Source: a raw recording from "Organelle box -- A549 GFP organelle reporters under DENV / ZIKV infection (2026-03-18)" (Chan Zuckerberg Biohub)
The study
Live A549 human lung adenocarcinoma cells, each well carrying one GFP-tagged organelle marker, were imaged in 3D on a spinning-disk confocal in two uninfected wells, one Dengue-virus well and one Zika-virus well. The collection allows organelles and cell shape to be compared across these conditions.

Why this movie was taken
It is one uninfected control field (well A2) of 16 control fields with this marker, and was not chosen for what it shows. Left: GFP-tagged TOMM70, a mitochondrial outer membrane marker, as a maximum projection that may not span the whole cell depth; it is reduced in size and shown with gamma 0.7 and fixed contrast, so the brightest parts can saturate. Right: label-free phase of the same field, one plane, reconstructed from brightfield. There are only 4 frames, at 0, 6, 12 and 18 h after the first frame; scale 0.353 µm per pixel. Cells can move, divide or detach unseen between frames. No correction for bleaching, drift or focus was added. Fields of one well may overlap and are not independent replicates.

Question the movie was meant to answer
Without added virus, what do the mitochondrial signal and the cells' shape, number and position look like over 18 h, and does anything change?

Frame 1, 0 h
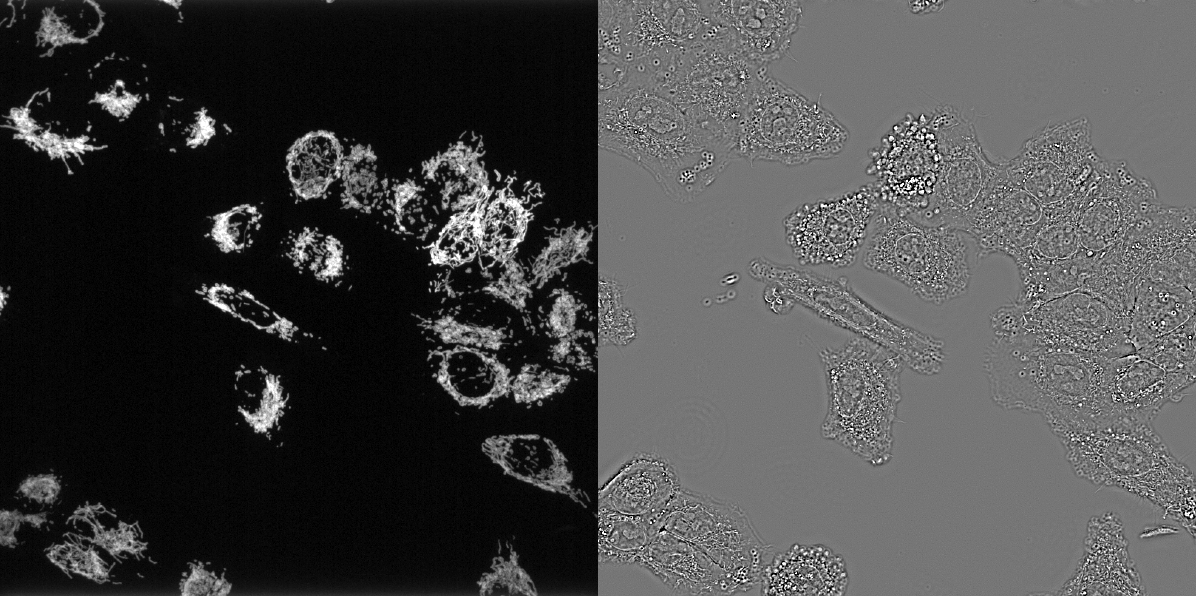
These A549 lung adenocarcinoma cells carry GFP on TOMM70, an outer-membrane receptor that helps bring chaperone-bound precursor proteins into mitochondria, so the signal traces mitochondrial shape and placement but not respiration or membrane potential. In other work, mitochondria move on microtubules and balance fusion against fission, and TOMM70 also links to MAVS antiviral signalling, which makes it a sensible marker beside Dengue and Zika wells. This uninfected field shows what growth, migration and time in culture do on their own.

The culture is subconfluent: most cells are spread and attached in islands, with open substrate between them and a few cells nearly alone. Mitochondria gather around dark, unlabelled nuclei, as a cage in some cells and as a one-sided crescent in others, such as the solitary cell below the spindle-shaped one. Shape varies too, from long tubules reaching outward to short rods in a central cell, so mixed morphology exists without added virus. The spindle cell lines its mitochondria along its long axis, probably reflecting its polarised shape.

A few cells are packed with refractile granules, possibly lipid droplets or vacuoles, or early stress. The most granular one still holds a fine tubular cage, which argues against wholesale mitochondrial fragmentation there. No cell is clearly in mitosis.

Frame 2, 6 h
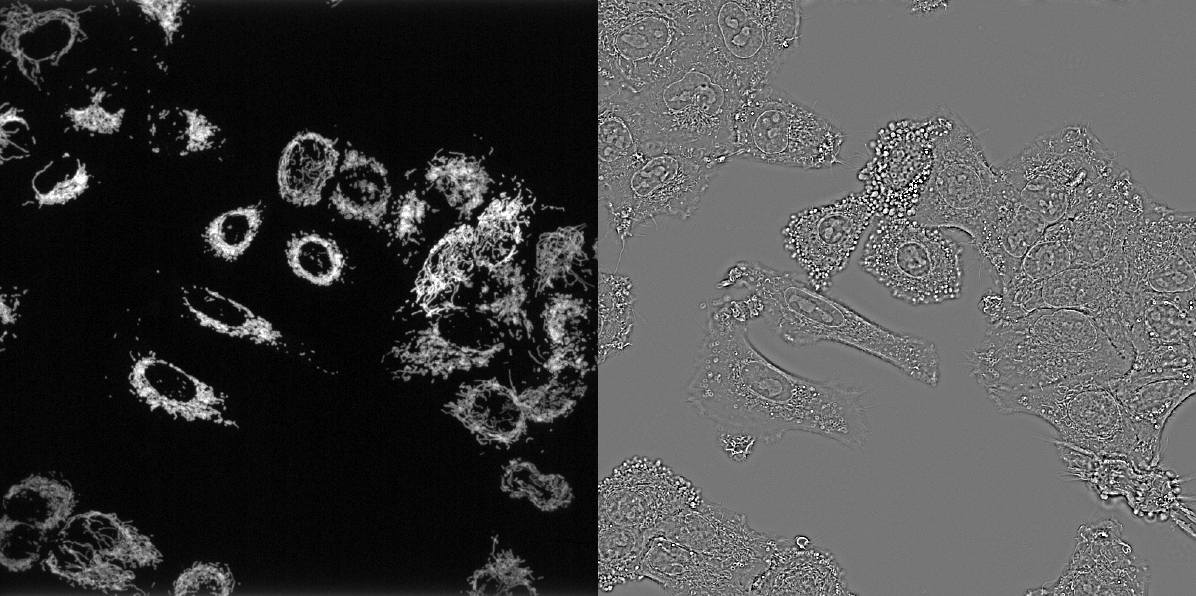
The uninfected cells are dividing as well as migrating. At the lower end of the right-hand island, a previously spread cell has drawn in to a figure-of-eight, most likely caught in cytokinesis. Retraction fibres still hold its former outline, blebs stud one lobe, and its mitochondrial mass narrows from about 14.5 µm across each lobe to 11 µm at the waist, probably a closing furrow. Threadlike mitochondria run lengthwise through that waist; in HeLa and other mammalian lines mitochondria are recruited to the furrow on microtubules (PMC3749163). Its dimmer projected signal is not loss, since a rounded cell can rise beyond the imaged depth. In the upper-left island, two smaller bright cells stand where one large crescent-bearing cell was, possibly another division.

The solitary cell below the spindle cell has most likely crawled roughly 30 µm toward open substrate, spreading into a broad, thin sheet. Its one-sided crescent is now a ring around the nucleus, so that crescent was a passing arrangement; mitochondria were probably carried along microtubules as the cell reshaped. The spindle cell stays elongated, its mitochondria still aligned.

The central short-rod cell and its granular neighbour also now show perinuclear rings. The central cell's margin looks more granular, but granules at several thin cell edges turn from dark to bright together, so a shifted focal plane explains at least part of this and of the crisper nuclei. The most granular cell keeps its tubular cage. Cells cover about 57% of the field, up from 50%, without an obvious culture-wide loss of TOMM70 signal.

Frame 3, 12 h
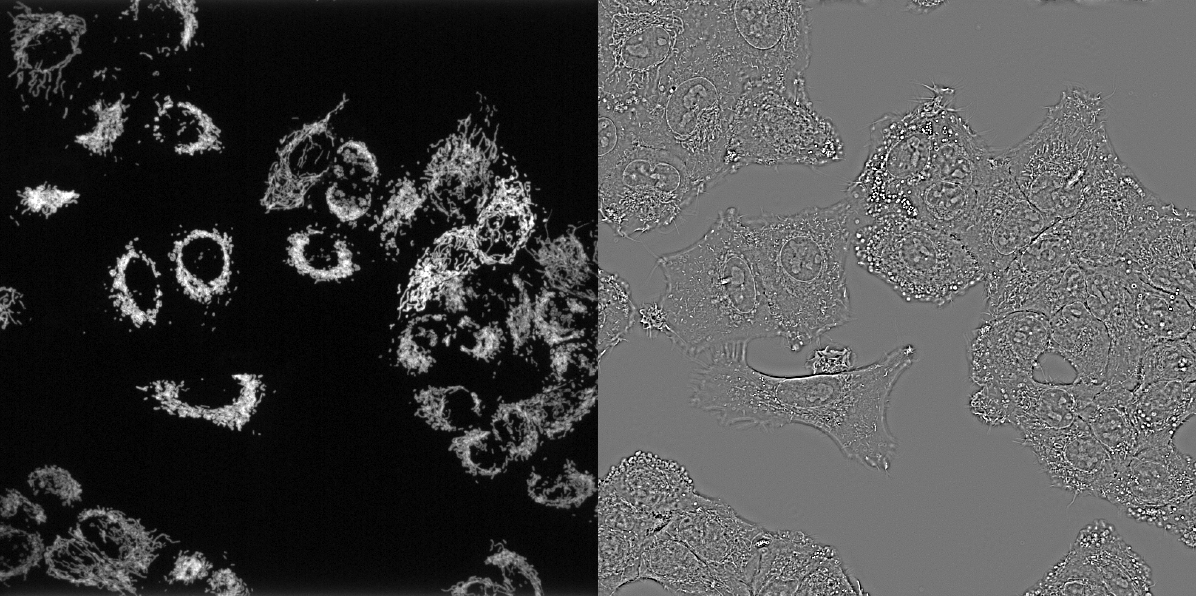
The uninfected culture keeps proliferating and spreading, and cells now cover about 65% of the field. Just above the central short-rod cell, a single mitochondrial ring has been replaced by two crescents around two closely apposed nuclei, the arrangement expected of recent daughters. At the left edge of the right-hand island, two smaller cells with mitochondrial masses on either side of a small gap suggest another division. These two events fell between frames, so cell rearrangement or a binucleate cell remains possible.

The figure-of-eight cell's place is now occupied by spread cells with round nuclei and distinct nucleoli, as expected if cytokinesis finished and the daughters flattened again. Which of them are the daughters is uncertain, because neighbours have shifted into the same area, but nothing there suggests detachment or death.

The concave-edged, polarised cell, whose mitochondria form an arc, is most likely the former solitary cell: it lies about 13 µm from that cell's last position and carries nearly the same summed TOMM70 signal. Its ring has opened along the concave edge. The spindle cell and the granular cell above it have probably become the two broad, touching cells, though which is which is unclear.

The most granular cell has fewer refractile granules and a drawn-out but still tubular network, so progressive stress looks less likely there. The central cell's ring has opened into a horseshoe, again showing that perinuclear arrangements are temporary.

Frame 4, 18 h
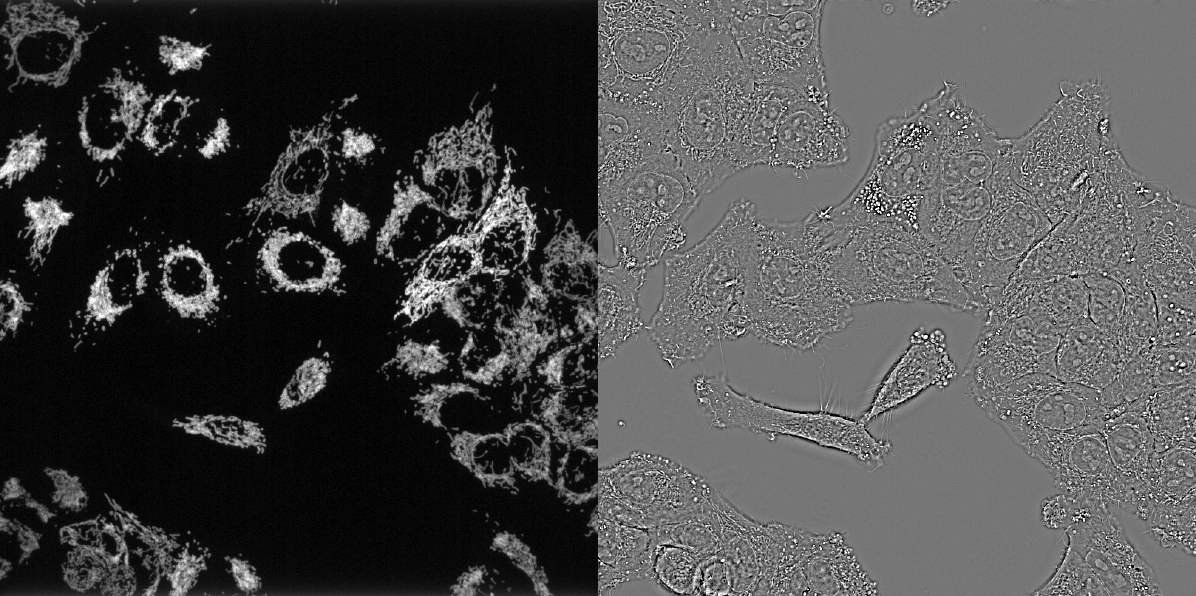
The polarised cell with the mitochondrial arc has most likely divided. Two narrow cells, touching only at their tips, now occupy its place, each with a compact mitochondrial mass. Together they carry about 90% of the earlier cell's summed TOMM70 signal, split almost equally, as expected if one cell's mitochondria were shared between daughters. Fine, hair-like fibres over the vacated substrate, probably retraction fibres, fit rounding followed by daughters moving apart. Division itself was missed, so arrival of a second cell remains possible but less likely.

In the upper-left island, one nucleus has apparently become two, with a cleft between them; a second nuclear pair at the top edge may be another division or a cell entering the field. The paired nuclei above the central cell now have compact mitochondrial masses on their outer sides, supporting recent division, though one binucleate cell is not excluded. Two rounded, thick-edged cells pressed together in the lower-left island, with mitochondria filling their bodies, are probably fresh daughters.

The central cell has spread, its horseshoe closed into a ring, and it now joins the two broad cells in a continuous sheet. The most granular cell's refractile granules have gathered in dense clusters, so whether it is stressed stays open, yet its network remains tubular. Cells cover about 71% of the field and mitochondria occupy more of it, while average mitochondrial brightness is unchanged from 12 h. Growth and motility therefore reorganise mitochondria without added virus, with no clear culture-wide fragmentation or TOMM70 loss.

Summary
A549 cells divide and continually rebuild their shape and contacts, and their mitochondria are repositioned with them, probably by microtubule transport known from other work. At 0 h the uninfected cells form loose islands, with TOMM70-marked mitochondria as cages, crescents, long tubules or short rods. By 6 h the solitary cell has probably migrated about 30 µm and spread, its crescent becoming a ring, while a figure-of-eight cell with retraction fibres and a mitochondria-filled waist on the right-hand island is most likely in cytokinesis. By 12 h its place holds spread cells. Two crescents around closely apposed nuclei have replaced one ring above the central cell, suggesting division, and the former solitary cell is probably the polarised cell with a mitochondrial arc. By 18 h two narrow cells sharing about 90% of its TOMM70 signal almost equally stand in its place, probably daughters. The upper-left island also has a new nuclear pair, a rounded pair sits in the lower-left island, and the central cell has joined a continuous sheet. Most divisions and identities remain inferred across the six-hour gaps.

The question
The movie answers partly. Mitochondrial arrangement, cell shape and position clearly change without virus, as the 0, 6, 12 and 18 h frames show in the cells near the centre. Cells cover about 50, 57, 65 and 71% of the field in turn, through spreading and probably division: one likely cytokinesis at 6 h, paired nuclei at 12 and 18 h and the two narrow cells at 18 h. Cells were not counted and can cross the field edge. TOMM70 signal persists without clear culture-wide loss or fragmentation: its summed signal rises by about a third, and mean mitochondrial brightness falls about 10% by 6 h, then stays level. Saturation, projection depth and uncorrected focus or bleaching prevent reading small changes. One field cannot represent the well, and there is no virus comparison here.

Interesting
1. Refractile granules may track spreading or metabolic state rather than damage. The central cell looks more granular at 6 h, though a focal shift explains at least part of that, and is much smoother when spread at 18 h; the lower-edge granular cell also spreads. The most granular cell keeps dense clusters at 18 h, against a simple rule. Confidence is moderate for the smoothing, low for the 6 h gain and for any cause. Lipid and lysosome dyes with frequent imaging through focus would test it.

2. Mitochondria in the paired-nucleus cells shift from crescents around the nuclei (12 h) to compact masses on opposite outer sides (18 h), holding roughly equal signal. This could reflect daughters polarising away from each other; confidence is moderate. Centrosome, membrane and DNA labels, imaged every few minutes, would test it and exclude a binucleate cell.

3. Neighbours differ persistently in TOMM70 brightness: a bright group in the right-hand island stays brighter than the field average throughout, although its own mean falls by about a fifth, mostly by 6 h. Inherited expression, mitochondrial mass or cell thickness could explain it. Confidence is moderate for the pattern, low for cause. Lineage tracking, full-depth stacks and a second mitochondrial marker would separate these.

